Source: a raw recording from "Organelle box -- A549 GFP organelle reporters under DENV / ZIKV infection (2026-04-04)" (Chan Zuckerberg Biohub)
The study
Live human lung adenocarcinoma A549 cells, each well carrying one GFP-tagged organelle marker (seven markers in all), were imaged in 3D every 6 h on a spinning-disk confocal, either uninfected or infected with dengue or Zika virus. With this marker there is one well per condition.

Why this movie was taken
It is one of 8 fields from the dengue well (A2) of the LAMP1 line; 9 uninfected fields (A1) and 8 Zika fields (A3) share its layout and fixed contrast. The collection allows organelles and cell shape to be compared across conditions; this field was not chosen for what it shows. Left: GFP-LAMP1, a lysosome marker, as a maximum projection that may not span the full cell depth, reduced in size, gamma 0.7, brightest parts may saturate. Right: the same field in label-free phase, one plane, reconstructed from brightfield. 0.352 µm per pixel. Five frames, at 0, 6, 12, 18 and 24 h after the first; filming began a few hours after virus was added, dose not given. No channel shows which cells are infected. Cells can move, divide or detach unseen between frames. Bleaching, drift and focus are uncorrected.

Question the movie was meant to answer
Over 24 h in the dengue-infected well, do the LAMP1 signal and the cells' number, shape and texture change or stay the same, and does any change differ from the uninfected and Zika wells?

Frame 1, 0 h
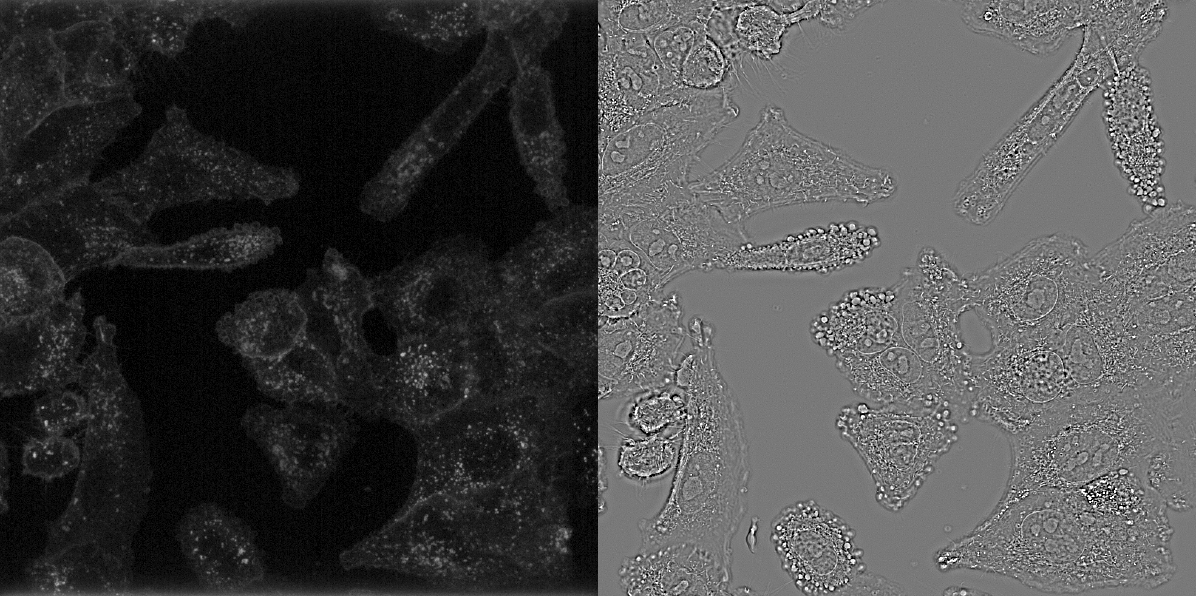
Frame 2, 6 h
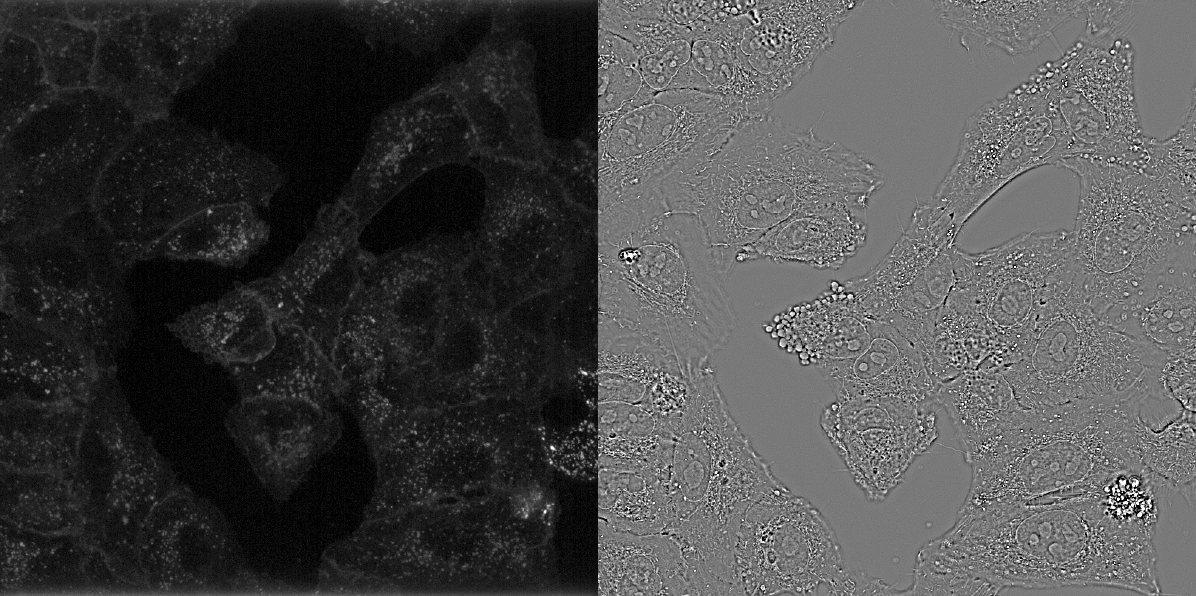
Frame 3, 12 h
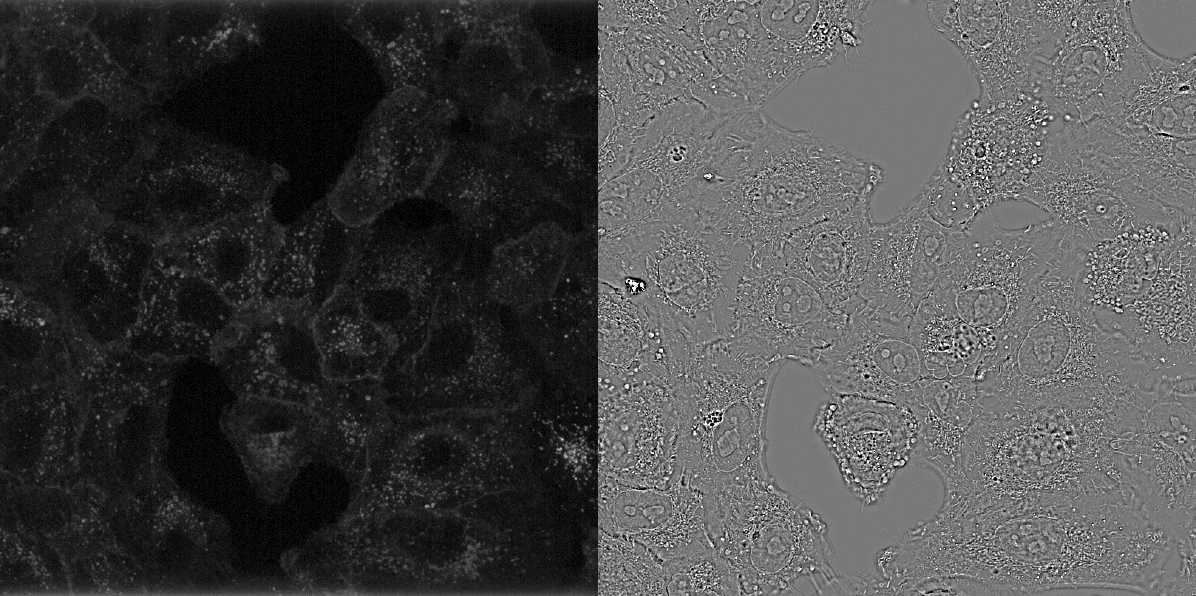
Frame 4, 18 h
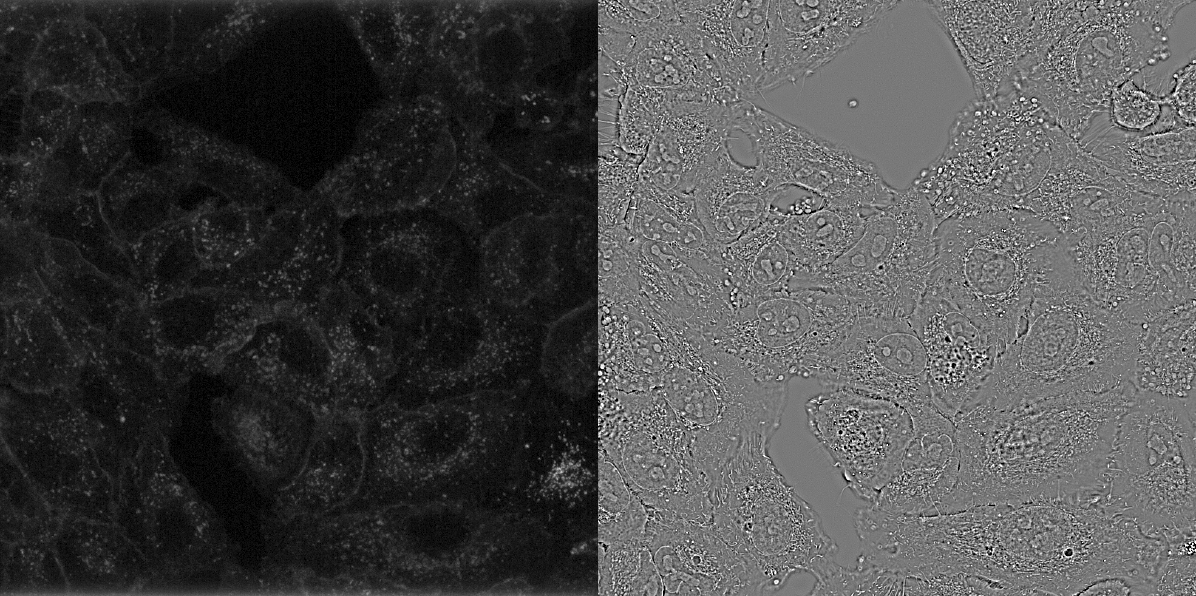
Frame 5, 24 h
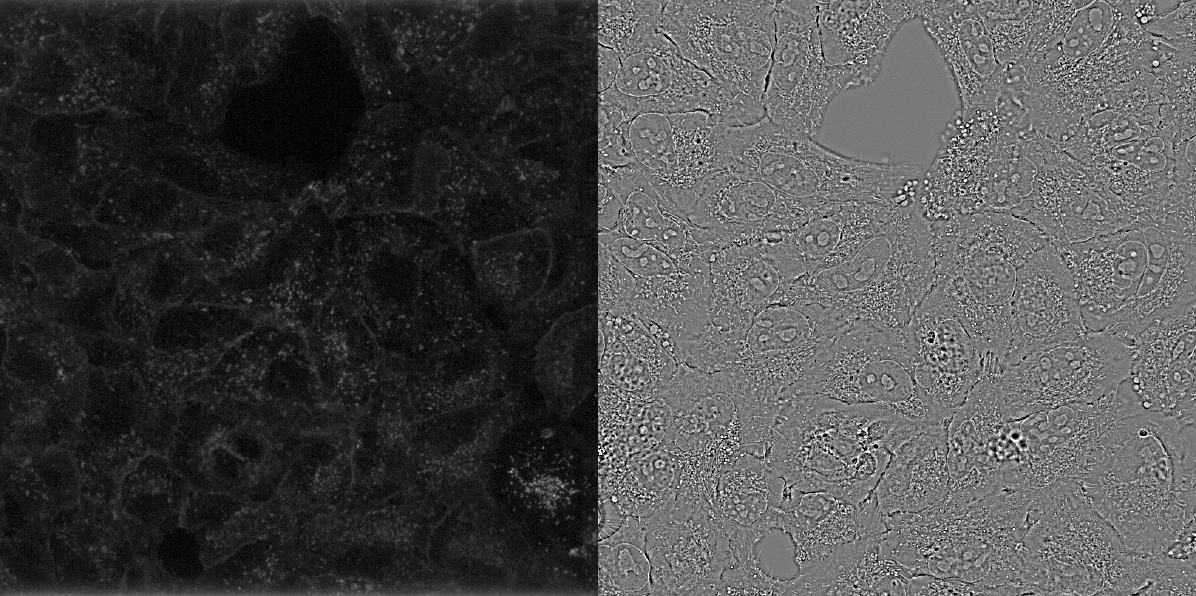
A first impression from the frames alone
One cell's LAMP1 changes from puncta to a haze, then to a bar and a line between two dark nucleus-like areas. Seen: at 0 h this cell has discrete, fairly coarse LAMP1 puncta like its neighbours. At 6 h they have given way to a juxtanuclear haze. At 12 h a bright straight bar with a stem borders a dark area, at 18 h the haze is broad, and at 24 h LAMP1 rings two dark areas and runs as a line between them. Neighbours stay punctate, so a simple focus change fits poorly. The cell also spreads less than its neighbours, and its interior becomes granular. Inference: LAMP1 may be held in ER or Golgi, lysosomes may be fragmented or tightly packed around a central microtubule organiser, or the line may be cytoplasm or membrane squeezed between two nuclei of a binucleate cell. Infection is one possible cause, but nothing here marks it.

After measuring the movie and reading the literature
Lysosome marker packs between one cell's two nuclei
In one cell that appears to have two nuclei from the first frame, the lysosome marker changes from separate dots to a fine cloud and later forms a line in the narrow gap between the nuclei; similarly fine clouds occur in uninfected wells, so nothing ties this to dengue.

What cannot be tested comes first. There is no DNA, Golgi, ER or infection marker and no z-stack here, so the nuclei, the identity of the haze and its cause are inferred.

The reported change is real in 1 of 1 tracked cell. DENV_1 overlaps this field and shows the same cell at a constant offset at all five times. Puncta, haze, bar with stem, broad haze and line appear in both exposures, which excludes noise and compression but adds no second cell.

Fine contrast in the lysosome-rich area fell from 0.25 to 0.17-0.19 at 6-18 h while mean signal rose about 1.4-1.6-fold, and DENV_1 agrees. The field stayed punctate. Blurring the 0 h cell can match the lower contrast but not the lower skew, and the 12 h bar has a sharp 1.75-px edge. Simple defocus is therefore unlikely, though overlap of vesicles along depth in the maximum projection, or a slab that misses part of the cell, could still contribute.

The bar and line have a plain anatomical setting. The bar follows a straight phase edge at 12 h; the 24 h line, about 1.8 um wide, runs between two dark nucleus-like outlines, 2 px from a phase line, and ends inside the cell. Phase already shows two stacked ovals at 0 h, so the double or cleft nucleus probably preceded the change. The best reading is LAMP1-bearing cytoplasm against and between nuclear faces, with a dense juxtanuclear cloud. One measurement goes against packing alone: signal summed over a crude outline rises 1.55-fold by 12 h while the field median falls, so more LAMP1, or more of the cell in the projected depth, is also required. Golgi or ER passage remains possible.

Dengue has no support. Tiles with equal haze number 25/524 in uninfected, 17/431 in Zika and 0/272 elsewhere in the two overlapping dengue fields; brightness-matched, 8/169, 7/259 and 0/70. Tiles are not cells. Bright haze is thus uncommon, and this cell is unusual in its field, but not because of a condition that these data identify. Of 16 ridge hits viewed, none but the target was a convincing internuclear line; binucleate cells were not counted.

No paper accompanies the record. The nearest opened paper describes organelle crowding as a hypothesis for nuclear grooves, with vimentin rather than LAMP1. What is left as new is a single example of LAMP1 in a cleft between nuclei. It is most likely ordinary organelle packing in an unusual cell; the archive's z-stacks and predicted nuclei could check it.

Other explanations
1. LAMP1-GFP in Golgi or ER, or newly made LAMP1 passing through them (about 15%). For: fine texture, Golgi-like bar with stem, and the rise in summed signal. Against: granules in phase match the haze; similar texture in uninfected wells. Needs Golgi and ER markers: not available.

2. True fragmentation or size change of lysosomes, from stress or infection (about 10%). For: loss of skewed bright puncta that blur alone does not mimic; coarse dark granules at 18-24 h. Against: infection unmarked; equal texture in 25/524 uninfected tile-times versus 0/272 in the rest of the dengue fields.

3. Depth or partial-projection effect in this cell as the whole cause (about 7%). Gaussian blur of the 0 h cell with sigma 1.3-1.6 px reaches the observed contrast (0.18-0.16) but leaves skew at 1.39 against 0.88-0.97 observed (DENV_1 1.33-1.37 against 0.84-1.11), and the 12 h edge is sharp. Simple defocus is unlikely; overlap along depth or a shifted slab remains possible.

4. Newly divided cell with membrane between daughters (about 3%). LAMP1 does outline cell borders, but the line ends inside the cell and two ovals were present at 0 h.

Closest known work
Nearest opened: PMC7590159 (passages): nuclear grooves aligned with vimentin in MEF 3T3 cells, and a cited hypothesis that organelles crowd into nuclear indentations. Same: cytoplasm-filled nuclear groove. Differs: vimentin, no LAMP1 passage returned, other cell type. Left as new: one example of LAMP1 signal in such a cleft.

PMC8834581 (opened, passages): Golgi positioned by centrosome and microtubules. Same: central organelle cloud. Differs: Golgi, not lysosomes between two nuclei.

PMC9640912 (opened, passages): perinuclear ER signal rises over about 20 h in DENV-infected, not uninfected, cells. Same: perinuclear brightening in a dengue time course. Differs: ER marker, infection reporter, n=12-14 cells.

PMC10354229 (not opened, abstract only): RUFY3 positions LAMP1 endolysosomes in a pericentriolar cloud in macrophages. Same: LAMP1 cloud. Differs: phagocytes, no nuclear cleft.

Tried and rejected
Brightness-matched non-overlapping tiles as hazy as the cell at 6, 12 and 18 h combined: uninfected 8/169, Zika 7/259, other dengue 0/70. This cuts both ways: haze is not dengue-specific, yet bright haze is rare and this cell stands out from the rest of its own field. At 12 h alone uninfected gives 1/38. Random overlapping patches gave 1-9% in uninfected and 2-8% in Zika movies, superseded by the tile counts.

A thin-ridge search at 24 h ranked the target 2nd in main and 1st in DENV_1 (positive control). Of 16 hits viewed, one was the target and the others looked mainly like cell borders or bright lysosome clumps; 0 convincing second internuclear lines. Binucleate cells were not counted, so the frequency of the line among them is unknown. A candidate in uninfected 8 at (288,290) looked more like a cell border.

A pure packing account was weakened by the rise in summed signal, and pure blur was weakened by skew and edge sharpness.

